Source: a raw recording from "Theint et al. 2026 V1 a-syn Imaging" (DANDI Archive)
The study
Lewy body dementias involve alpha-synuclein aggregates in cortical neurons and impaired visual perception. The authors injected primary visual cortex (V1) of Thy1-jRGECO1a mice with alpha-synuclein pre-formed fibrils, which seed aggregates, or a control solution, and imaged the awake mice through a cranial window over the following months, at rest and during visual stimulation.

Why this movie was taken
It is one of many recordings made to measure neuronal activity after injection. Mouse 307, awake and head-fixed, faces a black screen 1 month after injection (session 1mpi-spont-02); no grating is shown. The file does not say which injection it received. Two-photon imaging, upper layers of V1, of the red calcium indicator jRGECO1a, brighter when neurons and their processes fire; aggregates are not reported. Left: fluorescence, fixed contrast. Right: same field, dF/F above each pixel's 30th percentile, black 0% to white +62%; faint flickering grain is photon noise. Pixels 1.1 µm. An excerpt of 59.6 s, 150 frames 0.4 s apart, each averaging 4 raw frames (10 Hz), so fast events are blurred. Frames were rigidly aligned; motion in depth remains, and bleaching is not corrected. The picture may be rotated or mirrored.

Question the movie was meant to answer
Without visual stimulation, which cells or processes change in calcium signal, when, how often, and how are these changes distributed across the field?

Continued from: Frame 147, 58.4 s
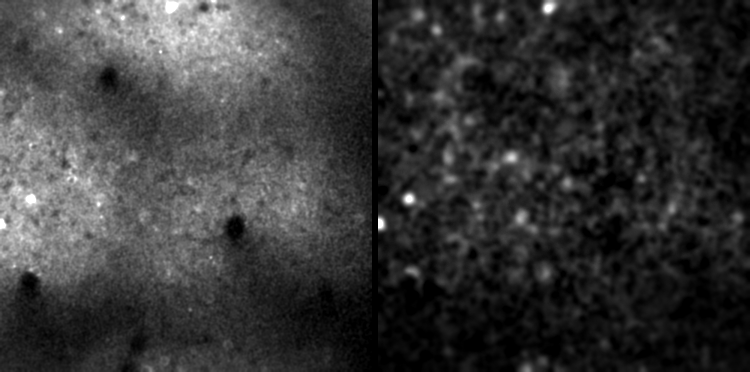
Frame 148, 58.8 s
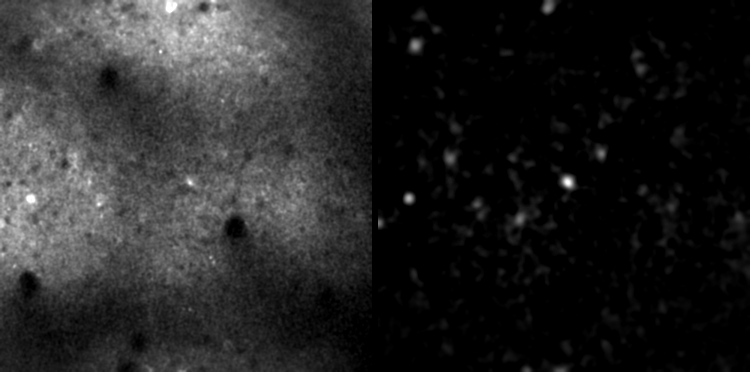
The broadly raised neuropil signal falls by about 10% within 0.4 s, while a few pyramidal neurons stay active or newly fire against the dark background. The clearest is a soma on the lateral-patch side of the central vessel: moderately elevated at 58.4 s, it jumps to near the top of the scale and brightens in raw fluorescence too. It is the neighbour of the ringed cell that was active in the first two seconds. A large rise in one compact cell while its surroundings dim most likely reflects a spike burst. A cell near the field's outer margin, beyond the upper vessel, and another above the central vessel also rise, more modestly.

The lateral-patch soma dims but remains strong, consistent with clearance or weaker firing. The border cell beside it drops sharply, ending its sustained activity, and the leading soma between that patch and the central vessel is nearly lost.

The fall is similar in every region, and the vessels, dark nuclei and cell outlines are unchanged from 58.4 s. Waning shared input is therefore the likelier cause, and 0.4 s is long enough for this fast indicator to lose most of a neuropil signal.

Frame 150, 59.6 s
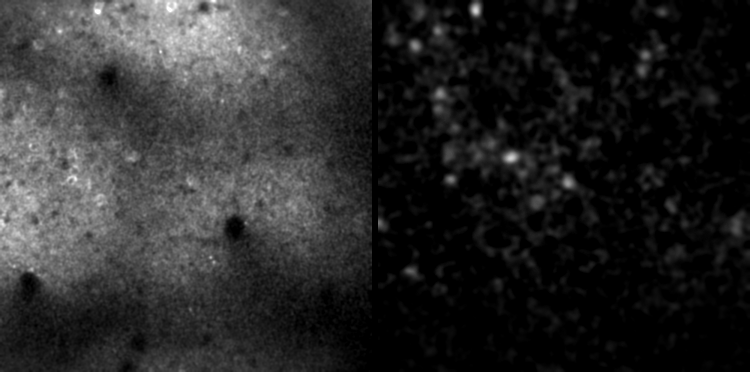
Pyramidal activity passes through one more field-wide lull, and then a partly new group appears. At 59.2 s the soma on the lateral-patch side of the central vessel falls from near the top of the scale to a trace, and the strong lateral-patch soma returns to baseline. Both drops fit calcium clearance: with a half-decay of 0.1 to 0.2 s in other Thy1-jRGECO1a mice (PMC6181368), little signal need remain after 0.4 s. The touching pair of rings in the lateral patch, the dark nuclei and the capillaries stay in view at 59.2 s, so the tissue has not left focus.

By 59.6 s the first soma is moderately elevated again, so it probably fired a second burst, while the lateral-patch soma stays near baseline. A ringed soma between that patch and the central vessel now leads, with another at the upper patch's far edge, amid weakly recovering neuropil. Both were active a few seconds earlier, so they too probably fire repeatedly. Throughout this excerpt, compact changing bursts are the firmest evidence of spontaneous firing. The field-wide lulls are probably shared changes in neuropil activity, but without a record of behaviour or depth their cause cannot be settled.

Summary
In awake V1, pyramidal neurons receive recurrent, thalamic and arousal-related input. Spikes admit calcium, jRGECO1a brightens, and clearance dims it, by half in 0.1 to 0.2 s in other Thy1-jRGECO1a mice (PMC6181368). Without a grating, scattered somata brightened in small, changing groups. Most clear rises lasted 0.4 to 0.8 s, and a few stayed up longer (one in the upper patch from 14.4 to 16.8 s). Neuropil rose with them near 4.0, 6.0, 34.8 to 36.0, 53.6 to 54.0 and 56.8 to 58.4 s, possibly reflecting shared input.

The neuropil also dipped across the field near 9.6, 12.4, 22.0, 31, 42.4, 48.4, 55.6 and 59.2 s. Fluorescence fell by only about 6 to 19%; the activity map, which shows rises alone, makes this look like darkness. Over these dips the field averaged 8% low while fixed, calcium-insensitive specks kept their brightness, and mostly the same vessels, nuclei and rings stayed in view. Brief shared lulls in neuropil activity are therefore more likely than loss of focus, though a slight shift is not excluded. Depth movement is clearest elsewhere, at 35.6 to 38 s and 52 to 55 s, so the two broad brightenings at 36.0 and 53.6 s, and the apparent turnover of cells around them, need the most caution. Bleaching of about 7% makes early neuropil look brighter and late neuropil darker; no other progressive change is evident.

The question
Largely answered for the clearer events. Counting rises of at least 25% over a soma's surroundings, about 100 cell-sized sites were active, about 190 times in a minute. About 60 did so once, the rest two to six times. They were spread through the upper and lateral patches, around and beyond the central vessel, and in the dim lower band, where shadow hides some. Repeaters include a soma beyond the central vessel (8.4, 10.0, 13.2, 20.8, 35.6 and 53.6 s) and the lateral patch's ringed soma (4.0, 13.6, 25.2, 34.4, 46.4 and 53.6 s). Touching neighbours differed in timing (3.6 to 6.0 s). The best evidence of firing is cells that rose while their surroundings were dim: at 10.0, 46.0 and 58.8 s. Spike rates cannot be given, and counts near 36 and 53 s may include refocusing. No individual process was followed convincingly. Nothing here shows an effect of alpha-synuclein.

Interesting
1. A ring-shaped soma pressed against the lower lateral vessel fires strongly near 5.6, 29.2 and 56.8 s, while the vessel's outline stays put. I think it is a pyramidal neuron that happens to lie there. Whether its bursts matter to the vessel would need the lumen labelled and its diameter tracked.

2. The neuropil lulls start within 0.4 s in most cases and usually end within about a second, a few to about ten seconds apart. Some cells fire through them. They could be moments of withdrawn common input or inhibition, perhaps linked to movement or arousal; that is a guess. Running, pupil and a calcium-insensitive marker imaged together would test it.

3. Some of the same somata are bright at 7.2 and 59.6 s, including one between the lateral patch and central vessel and one at the upper patch's edge. This could be a recurring ensemble or chance among cells that fire often. A longer record with many repeats would separate these.

